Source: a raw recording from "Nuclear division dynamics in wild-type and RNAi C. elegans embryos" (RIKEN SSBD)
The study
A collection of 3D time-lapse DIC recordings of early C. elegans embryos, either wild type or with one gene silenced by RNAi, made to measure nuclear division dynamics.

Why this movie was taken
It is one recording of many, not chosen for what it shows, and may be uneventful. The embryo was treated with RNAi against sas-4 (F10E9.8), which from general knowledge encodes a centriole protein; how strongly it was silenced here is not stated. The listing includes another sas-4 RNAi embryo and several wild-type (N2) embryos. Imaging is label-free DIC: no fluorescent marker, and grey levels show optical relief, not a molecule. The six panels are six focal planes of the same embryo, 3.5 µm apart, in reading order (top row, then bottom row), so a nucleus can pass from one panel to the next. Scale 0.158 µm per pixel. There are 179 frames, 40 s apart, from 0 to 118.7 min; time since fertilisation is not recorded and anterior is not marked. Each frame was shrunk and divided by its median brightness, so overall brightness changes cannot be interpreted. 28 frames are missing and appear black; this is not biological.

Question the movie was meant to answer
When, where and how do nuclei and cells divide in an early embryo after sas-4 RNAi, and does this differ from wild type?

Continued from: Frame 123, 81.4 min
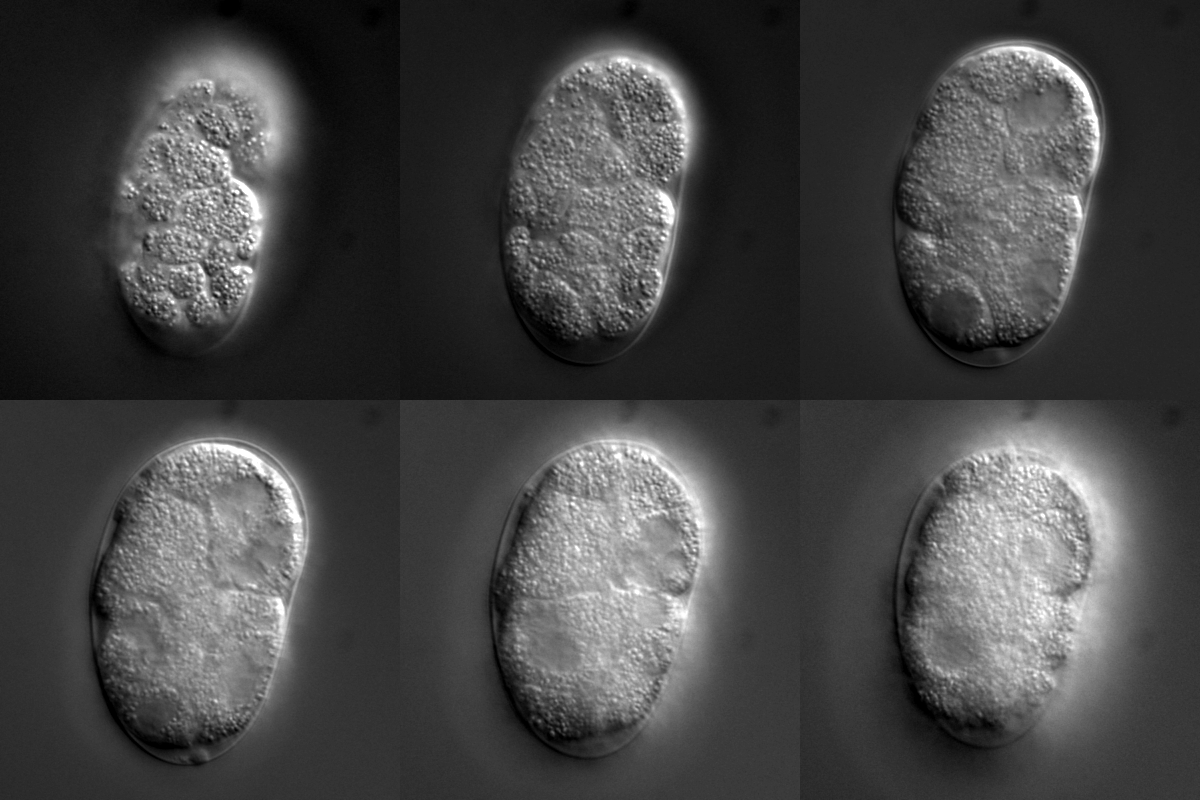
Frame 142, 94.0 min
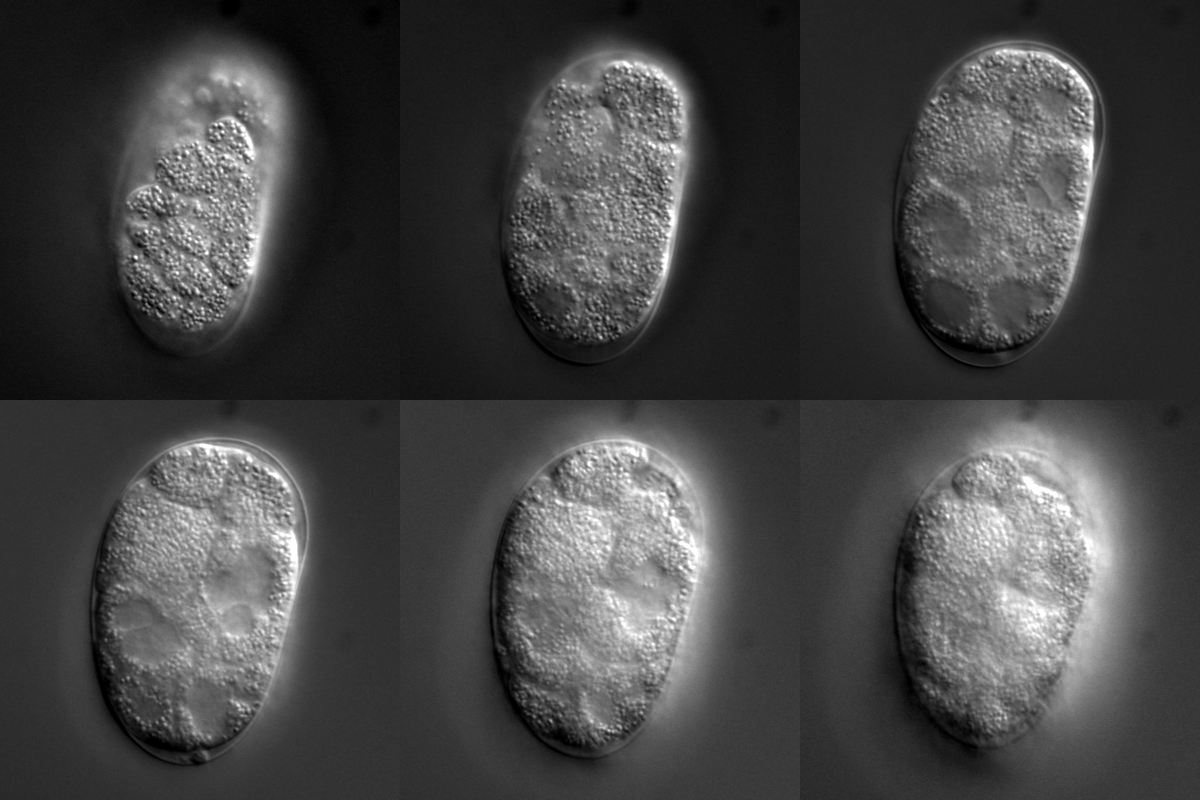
AB's anterior region has left mitosis and, with its neighbours, is rebuilding nuclei in a calmer cortex. The diffuse area on one anterior flank resolves into a disc between about 83 and 88 min. By 94.0 min, two broad smooth nuclei lie side by side at the anterior end, separated by a granular strip. They had different timing, so they need not be sisters. Clefts between the anterior lobes near the outermost plane shallow over the same interval, consistent with cortical relaxation.

A large lobed nuclear area with fine internal partitions is now prominent along the opposite flank from P1's lateral region. It may be AB's deeper nucleus moving outward; if so, that nucleus is lobed or clustered, weakening my case for two clean poles.

P1's lateral region loses its posterior clear area between 88.0 and 94.0 min, leaving irregular clear patches farther forward; another mitosis is possible, but displacement could explain this. The posterior tip meanwhile contracts into granular lobes that pull from the eggshell. The large lobe rounds up at about 88 min, still without a visible nucleus.

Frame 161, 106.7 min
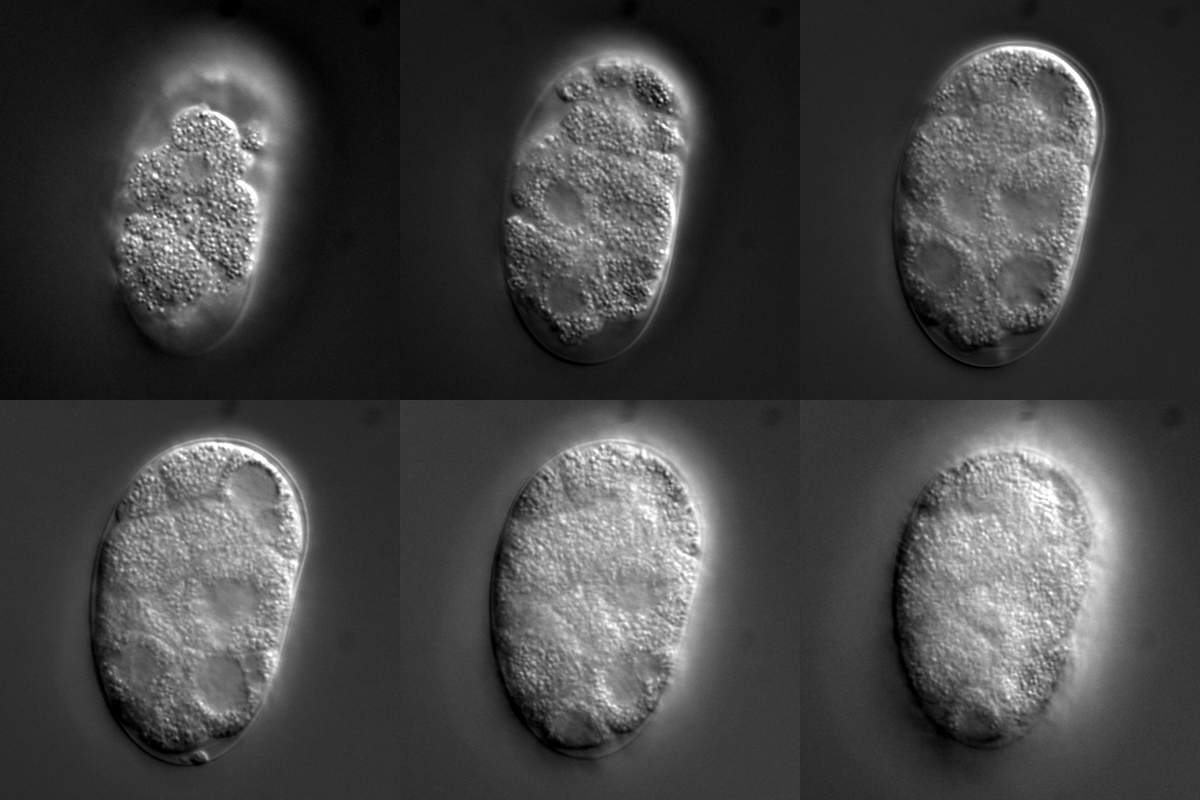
AB's descendants have passed through another round of mitosis and are rebuilding several smaller nuclei. The lobed cluster on the flank opposite lateral P1 loses its partitions and becomes one smooth area by 98.0 min, which is diffuse by about 101 min, consistent with envelope breakdown; the anterior nuclei lose clarity soon after. Lobes and clefts sharpen around them at 98.0–102.7 min, as expected if the cortex contracts at mitotic exit. By 106.7 min several well-spaced discs occupy this flank and the anterior half, including one deep at the anterior pole. Their separation makes some bipolar spindles plausible, perhaps through incomplete SAS-4 depletion, but scattered chromosomes could also do this and sister pairs cannot be traced.

P1's lateral region behaves differently: its patches become a single rounded clear area by 98.0 min, which persists with soft edges to 106.7 min without two clear poles. This supports my suggestion of another mitosis, probably a prolonged monopolar one. The posterior tip, after contracting, shows one disc from about 101 to 103 min, so that contraction probably marked mitotic exit. The large lobe still shows no nucleus.

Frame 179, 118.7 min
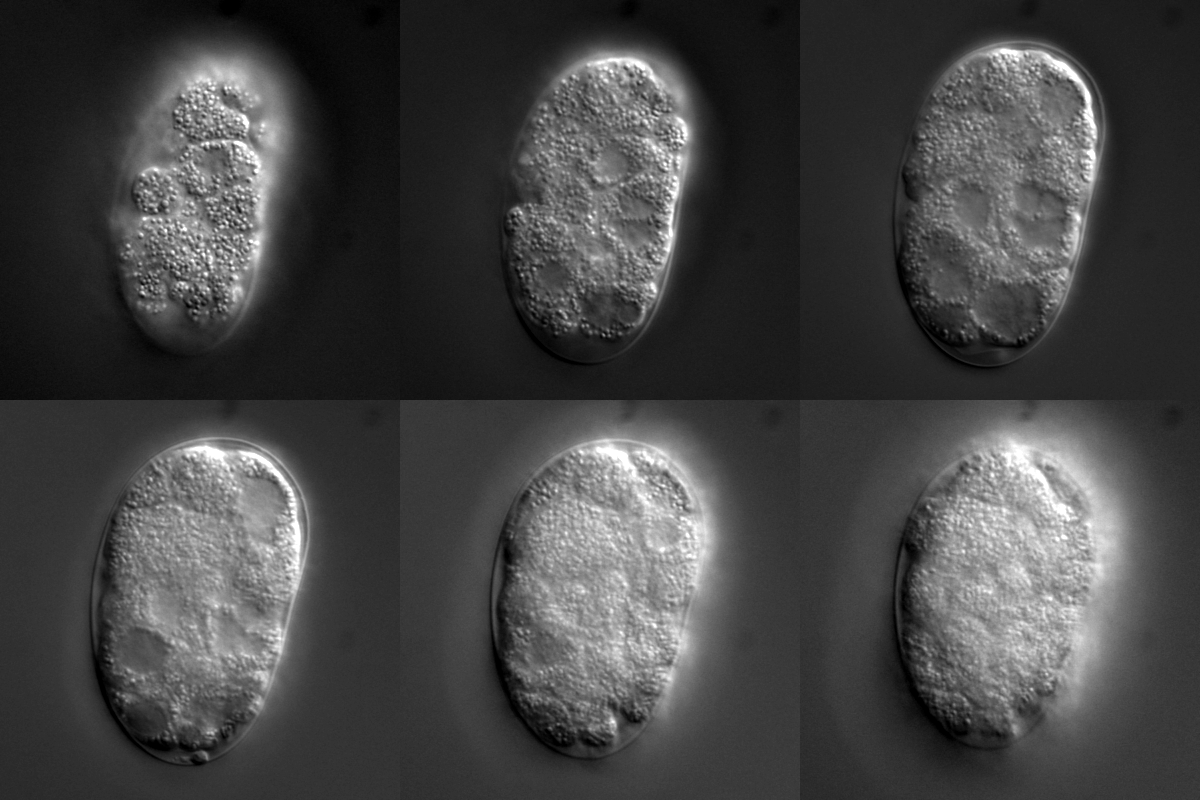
The embryo ends the recording with slow, uncoordinated nuclear cycles and few complete-looking divisions. P1's lateral region domes at about 108–110 min, then flattens. Its clear area gains fine internal lines by about 112 min that persist to the end, consistent with a lobed nucleus or clustered micronuclei after another failed segregation, though cortical folds could add such lines. P1's posterior nucleus loses its crisp edge as it broadens, perhaps nearing mitosis, and a small disc of uncertain origin appears on the flank in front of it.

AB's descendants are mostly in interphase: several anterior nuclei enlarge, one broad and sharply outlined at 114.7 min. Near the outermost plane, one lobe holds a nucleus while a nearby granular bleb without a visible nucleus rounds up, so cortical contraction still partitions cytoplasm independently of nuclei.

Wild-type embryos would normally have a few dozen cells by now. A normal first division followed by failed divisions in both AB and P1 fits loss of centriole duplication, while AB's later, better-separated nuclei leave partial SAS-4 depletion plausible; DIC alone cannot settle it.

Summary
The zygote's two centrosomes, normally supplied by sperm centrioles, behaved as working poles. Its pronuclei met and centred (0–1.3 min), and a bipolar spindle and first cleavage followed by 7.3 min. The larger cell, at the polar-body end, was AB; the smaller, where the pronuclei met, was P1. Both then failed to divide. AB lost its nuclear outline at about 18 min, contracted from 21–25 min, furrowed, and by 30 min had reabsorbed the furrow around one re-formed nucleus. P1 lost its outline by 20.7 min, contracted at about 25 min and re-formed irregular nuclear patches from 28 min. AB failed again at about 33–42 min, leaving a partitioned nuclear cluster, and P1 entered its next mitosis at about 39 min. AB's next mitosis (about 53–59 min) gave two well-separated nuclei. Later cycles were unsynchronised, cortical lobes often did not match nuclei, and division stayed abnormal to 118.7 min.

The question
The movie answers this partly. The zygote divided near mid-length by about 7.3 min. AB then cycled through failed mitoses at roughly 18–24 and 33–42 min, and P1 at roughly 20–26 min and from 39 min, without clean pairs of daughters. AB stayed ahead of P1, as in wild type. At 29.3 min AB shows a regressing furrow beside one smooth nucleus; at 45.3 min it contracts around a single clustered nuclear area. The separated nuclei at 61.4 min and multiple nuclei at 118.7 min show continued cycling, but not equal segregation.

In the N2 recording compared, AB furrowed soon after losing its nuclear outline and four cells with separate nuclei were present by 22–24 min. The other sas-4 embryo also divided once, then AB furrowed, re-formed one nucleus, reabsorbed its lobes by about 32 min and soon re-entered mitosis. The pattern fits failed centriole duplication, but poles, chromosomes, complete late boundaries and knockdown strength are unresolved.

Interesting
1. AB's second failed mitosis lasted about nine minutes, its first only five or six, while P1's first failed one was no longer than AB's. P1 is reported to have the stronger spindle checkpoint (PMC13104992), so a longer P1 delay was expected. Doubled chromosome number, or a changed spindle, might lengthen AB's later mitosis. The difference within AB is fairly certain; the comparison with P1 rests on DIC outlines and is less so. Test with histone and tubulin reporters, with and without checkpoint gene MDF-1.

2. A large P1 lobe with no visible nucleus persisted from about 56.7 min and rounded repeatedly (72 and 88 min). Furrows may isolate cytoplasm, whose cortex may cycle independently or be squeezed by neighbours. Its persistence is moderately certain, isolation is not. Test with membrane, histone and myosin markers, plus photoactivated cytoplasmic dye.

3. Better-spaced nuclei appeared in AB from about 60 min. Some centriole duplication may have escaped RNAi, or scattered chromosomes may have formed several nuclei. I have low confidence in either. Test by imaging centriole, tubulin and histone markers across graded SAS-4 depletion.

